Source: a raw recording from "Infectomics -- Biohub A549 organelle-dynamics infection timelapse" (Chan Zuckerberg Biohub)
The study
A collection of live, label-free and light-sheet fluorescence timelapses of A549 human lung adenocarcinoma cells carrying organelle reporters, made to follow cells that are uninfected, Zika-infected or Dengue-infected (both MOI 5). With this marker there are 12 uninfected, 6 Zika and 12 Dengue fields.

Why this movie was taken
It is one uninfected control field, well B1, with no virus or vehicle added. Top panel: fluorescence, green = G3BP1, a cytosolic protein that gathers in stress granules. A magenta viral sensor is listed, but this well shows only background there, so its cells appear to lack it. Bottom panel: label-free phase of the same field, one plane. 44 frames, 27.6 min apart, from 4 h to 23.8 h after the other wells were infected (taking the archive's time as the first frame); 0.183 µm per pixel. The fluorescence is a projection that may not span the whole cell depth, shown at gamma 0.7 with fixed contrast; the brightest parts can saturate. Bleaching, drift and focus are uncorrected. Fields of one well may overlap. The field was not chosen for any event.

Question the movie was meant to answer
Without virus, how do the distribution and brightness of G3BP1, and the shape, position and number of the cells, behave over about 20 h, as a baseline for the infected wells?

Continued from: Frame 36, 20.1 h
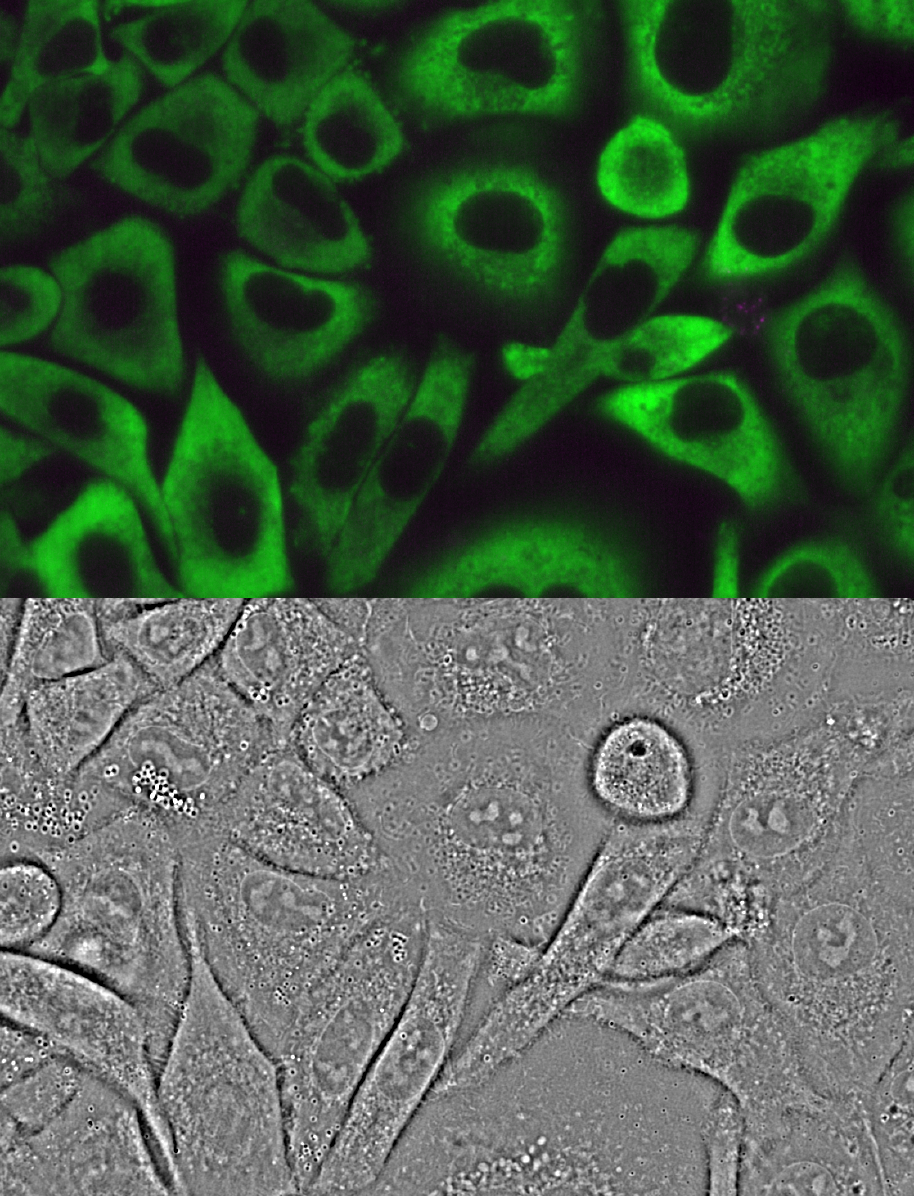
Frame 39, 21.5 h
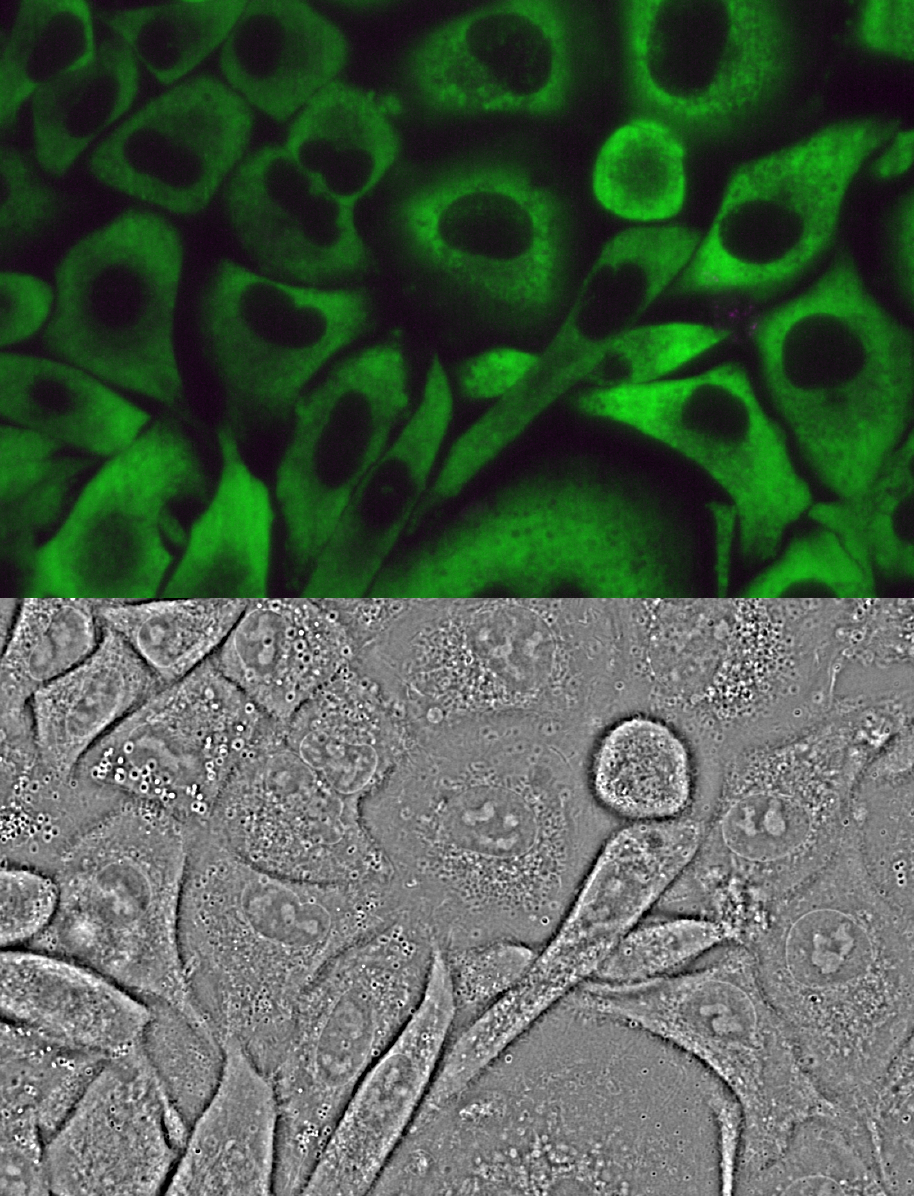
The upper left daughters move from post-mitotic recovery to renewed contact. Their beaded margins smooth as they flatten, probably as the cortex and adhesions stabilise. By 21.0 h they press together, and their G3BP1-poor nuclei become lobed near the contact. A thin G3BP1-containing strip still separates the nuclei. A boundary is not clear everywhere, so a persistent cytokinetic link is possible, but fusion is not shown.

At the upper right corner, a cell rounds on retraction fibres at 20.6 h and by 21.0 h is flattening again with a beaded margin. This is probably another division, but the corner hides its nucleus and any sister.

At the lower left, the bright triangular cell moves away, its blunt rear sharpening into a trailing point by 21.5 h. The elongated cell beside it withdraws most of its long tail by 20.6 h, leaving a thin strand, probably as rear adhesions release, and a neighbour spreads into part of the freed space.

The former blebber lengthens its foot, while the spindle cell's far end broadens from a knobbly tip into a smooth patch, consistent with re-attachment. The ball's vacuole-like body fades from the phase plane and the cell stays undivided, so no progression to death is evident. No cytoplasmic stress granules appear.

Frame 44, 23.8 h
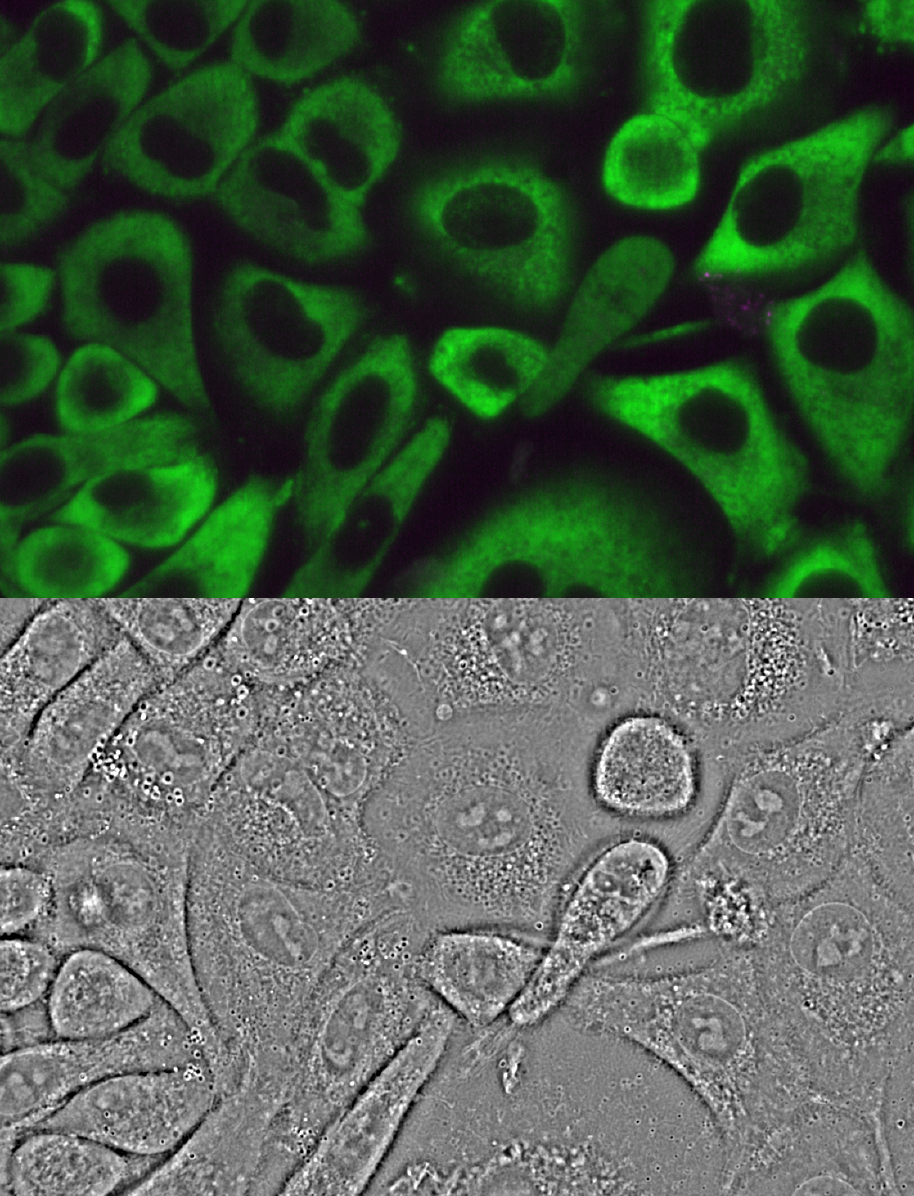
The crossing ends because both cells move. Between 21.5 and 23.3 h the bright spindle cell carries its nucleus and most of its cytoplasm over the former blebber, then compacts on the far side, leaving a thin G3BP1-containing tail; adhesions on that side probably pulled the body across. The former blebber keeps a sharp nuclear gap at 23.3 h, but by 23.8 h it has withdrawn its long foot and G3BP1 pervades its club-shaped body. Mitotic envelope breakdown with rounding fits best, but the movie ends before division can confirm it.

At the lower left, two neighbouring cells are balls filled with G3BP1 by 22.4 h, split by 22.9 h, and by 23.8 h their daughters have G3BP1-poor nuclei and are flattening.

The long-lived ball is still undivided nearly 14 hours after rounding, without visible lysis. Through frequent division, crawling and transient blebbing, this virus-free field shows no clear stress granules.

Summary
G3BP1 stays dispersed in the cytoplasm while these A549 cells crawl, bleb, divide and respread. It is kept out of nuclei, so it also reports mitosis: as cells round up, it fills the former nuclear space, probably because the nuclear envelope breaks down, and a G3BP1-poor nucleus returns in each daughter. Nine divisions are clear, around 6.3–6.8 h, 8.1–9.1 h (two), 12.3–13.2 h, 17.8–18.7 h (two), 19.2–19.7 h and 22.4–22.9 h (two). Two more are probable in cells cut by the field edge, at 14.1–15.1 h and 20.6–21.0 h. Rounding and splitting usually took one or two frames, but daughters flattened and regained clear nuclei at different rates.

Adhesion and cortex varied independently of division. Three compact cells at the centre diverged: one respread by 4.9 h, one blebbed until about 15 h and then crawled beneath a neighbour, and one rounded at 10.0 h and stayed round to 23.8 h. The crossing cells separated by 23.8 h. By eye, cells in view, edge cells included, rose from about 25 to about 32, while the G3BP1-covered area stayed near 60–70%, with smaller, closely packed cells at the lower left.

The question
The movie answers distribution clearly for this field: G3BP1 is cytosolic and nucleus-poor in interphase, more uniform in mitosis, and without clear stress granules from 4.0 to 23.8 h. The absence is meaningful because the same reporter does gather into many bright cytoplasmic granules in a dengue field of this experiment, more as time passes, whereas here granule-like spots do not increase. A fine texture around some large nuclei coincides with organelle-rich cytoplasm and is probably not granules. Very small or brief granules could be missed.

Shape, position and number are answered partly. Divisions and movement are clear, and no death by lysis was seen, but cells cross the field edges and the count is approximate. Brightness is answered poorly: neighbours differ persistently, and the median signal falls by about a fifth, which bleaching, imaged depth and cell thickness could each explain. One field cannot show variation between wells.

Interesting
1. The persistent blebber recovers after about 11 h, yet G3BP1 pervades its body at 23.8 h. Long blebbing may be a survivable cortical state (fairly confident). The ending could be mitosis or envelope rupture (unsure). Actin, chromatin and nuclear-envelope reporters, a caspase sensor and longer imaging would separate these.

2. The ball keeps its nuclear gap for nearly 14 h while widening from about 15 µm at 10 h to about 18 µm from 17 h on. It may be alive but unable to spread (moderately confident); arrest or senescence is a guess, and the widening could partly reflect depth. Integrin and cell-cycle reporters, a viability dye and full-depth volume would test this.

3. The upper left daughters still press lobed nuclei together at 23.8 h, while the binucleate cell seen at the start shows no division and two nuclear gaps at the field edge at the end. Incomplete cytokinesis may create long-lived binucleate cells (low confidence). A membrane label, photobleaching exchange between daughters, and tracking to the next mitosis would show whether cytoplasm is shared.

